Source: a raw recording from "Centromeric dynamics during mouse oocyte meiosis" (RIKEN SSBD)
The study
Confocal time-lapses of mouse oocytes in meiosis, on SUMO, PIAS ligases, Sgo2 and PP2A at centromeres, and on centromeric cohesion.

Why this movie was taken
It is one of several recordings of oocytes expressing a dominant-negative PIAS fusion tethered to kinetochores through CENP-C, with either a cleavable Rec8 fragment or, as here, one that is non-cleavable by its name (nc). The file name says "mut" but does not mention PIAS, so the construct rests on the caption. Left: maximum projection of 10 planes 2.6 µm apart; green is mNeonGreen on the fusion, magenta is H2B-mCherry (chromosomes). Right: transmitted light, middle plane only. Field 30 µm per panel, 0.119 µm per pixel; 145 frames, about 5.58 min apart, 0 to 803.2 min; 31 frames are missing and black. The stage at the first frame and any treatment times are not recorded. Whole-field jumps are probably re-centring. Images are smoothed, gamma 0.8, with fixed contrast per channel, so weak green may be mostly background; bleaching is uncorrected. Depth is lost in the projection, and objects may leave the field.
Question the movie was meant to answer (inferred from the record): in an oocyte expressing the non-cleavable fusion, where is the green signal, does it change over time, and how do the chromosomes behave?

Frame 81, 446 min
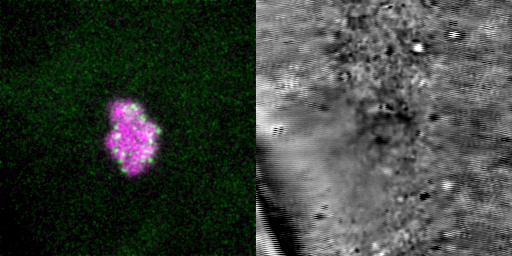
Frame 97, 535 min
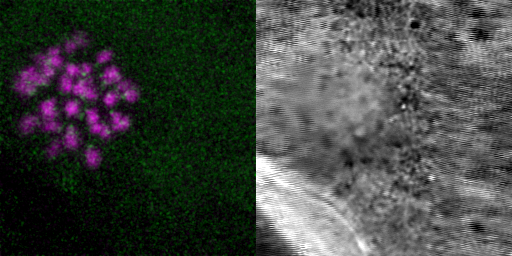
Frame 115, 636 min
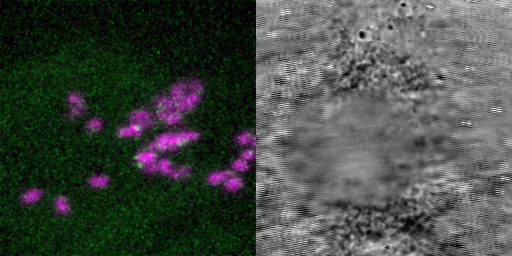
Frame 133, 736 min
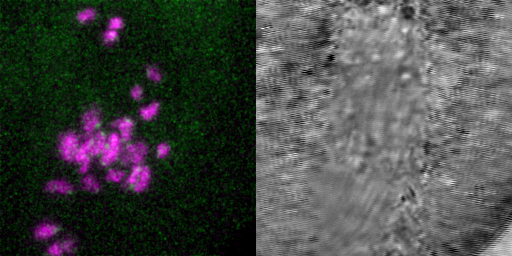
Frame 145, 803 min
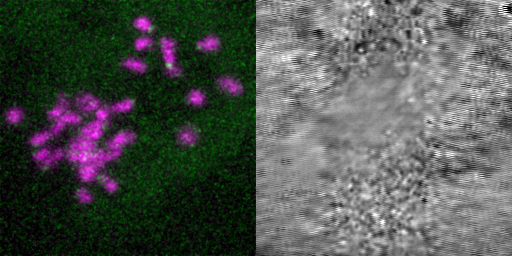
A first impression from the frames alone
Retained chromosomes open from a compact mass into more bodies than expected and never hold a metaphase II plate. Seen: the mass is compact until 446 min, opens from 469-474 min, and resolves into roughly 24-28 bodies at 535 and 686 min. No lasting plate forms by 803 min. Known: 20 intact dyads normally biorient and arrest in a tight metaphase II plate because Sgo2-PP2A keeps centromeric Rec8 uncut. Inference: some sisters may have lost cohesion at or after anaphase I. The loss would stay hidden while chromosomes were packed and be exposed when spindle forces returned. Splayed arms of intact dyads could also raise the count. An effect of the tether itself is possible, since no PIAS-free control exists.

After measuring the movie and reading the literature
Chromosomes scatter after the first egg division
In one of four mouse eggs carrying a fusion reported to block a SUMO enzyme at centromeres, the chromosomes stayed scattered after the first division, and many pieces were too small to be intact sister pairs, which fits an effect this laboratory is already cited for publishing.

Three tests the claim needs could not be made: pairing sister kinetochores (green too weak), a control in meiosis II (0 of 2 cleavable movies usable), and timing the loss (mass unresolved, then missing frames).

After meiosis I a mouse oocyte normally keeps 20 dyads, joined sister chromatids, and aligns them on a tight plate (established knowledge). In this oocyte the retained mass is compact to 446 min, opens by 469 min and scatters. From 500 to 810 min it forms no plate: thin-axis SD is never below 2.85 µm, median 3.43, against 1.95 and 2.14 in two siblings. That is 1 of 4 non-cleavable oocytes; two siblings form loose plates and the third is ambiguous. Half the L12 frames touch the field edge.

The first reader's count of 24-28 bodies is not evidence: my detector reads 24.5-26 on the 20 bivalents of meiosis I. DNA content says more. Total H2B divided by the median isolated body gives 20.2 in meiosis I, as it should, but 29-35 throughout meiosis II. Isolated bodies are smaller than even the smallest dyads would allow in 9 of 17 frames, against 0 of 115 meiosis I frames in four movies. Changing the gamma correction leaves this standing, and projected simulations of 20 dyads never produce it (0 of 120), whereas a mixture of dyads and single chromatids does (26 of 60). Total H2B rises late, but each body brightens in step, so added polar-body chromosomes are not needed to explain it. Against this reading, 8 of 17 frames do not fall below the bound, body area is what dyads would give, and the early opening is barely testable.

The best reading is that some sisters have separated in this oocyte (about 0.8). That is inferred. That dominant-negative PIAS caused it is untested here; a tether or dose effect remains possible. In L19 undersized bodies appear in 7 of 18 frames although it forms a loose plate, so scattering does not simply follow from separation.

The explanation is not new. The probable source, Ding et al. 2018, is titled for SUMO-dependent maintenance of centromeric cohesion after anaphase I. I could not open it. The nearest paper opened, PMC12436617, cites it for SUMO and PIAS being required to maintain pericentromeric cohesin after anaphase I. Single sisters after meiosis I are also known from Mps1 inhibition and loss of centromeric REC8. Only the variation between oocytes is left, and four oocytes are too few to interpret it.

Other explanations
1. All 20 dyads intact, arms splayed. For: peak count within error; area half of MI. Against: total/body 29-35, not 20; 9 of 17 frames below the dyad bound; simulated dyads 0 of 120. About 0.1.
2. Spindle or congression defect without cohesion loss. For: siblings have a spread phase, then a plate. Against: L12 does not gather in about 300 min, and the small bodies are unexplained. About 0.1 alone; may contribute.
3. (Timing) cohesion lost during anaphase I by failed Sgo2-PP2A protection rather than afterwards. Not resolvable: mass compact 402-446 min, next frames missing. About 0.2.
4. (Cause) Rec8-CENP-C tether or dose, irrespective of PIAS. No PIAS-free control. About 0.25.
5. Artefact. Projection of dyads did not produce the result in simulation; H2B per body rises with the total, against polar-body chromosomes entering. Individual outliers could still be polar-body chromosomes. About 0.05.
Rivals 3 and 4 are not exclusive of sister separation, so the figures do not add up to 1.

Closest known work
Nearest paper opened: PMC12436617 (passages): cites Ding for SUMO/PIAS in cohesin maintenance after anaphase I; shows single sisters at metaphase II, but from uninhibited separase.
Nearest overall: Ding et al. 2018 (no PMC id found, not opened): probably the same movies and conclusion.
PMC5612927 (passages): Mps1 inhibition, single sisters after MI in 82% of oocytes on spreads; protection route.
PMC8629431 (passages): loss of centromeric REC8 gives single chromatids after MI, with live H2B and CENP imaging.
PMC9194678 (passages): cites Ding for SUMO in the MI-MII transition only.
PMC8013787 (passages): deprotection at MII, background.
Left as new: only the difference in scatter between oocytes of one construct, and that may be in Ding et al.

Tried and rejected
Body count by peaks: rejected, as MI with 20 known bivalents gives 24.5-26.
Body area: 51% of MI, compatible with dyads, so not used as support.
Axis ratio: 0.65 in both L12 and L19, does not separate them.
Absolute H2B across stages: rejected because it rises with time.
Kinetochore pairing from green: too weak in MII.
Cleavable movies as MII controls: unusable. Sixth movie: refused.
The early opening window (frames 86-100) gave only 1-5 testable frames, 0-2 below the bound, so separation there is not shown.

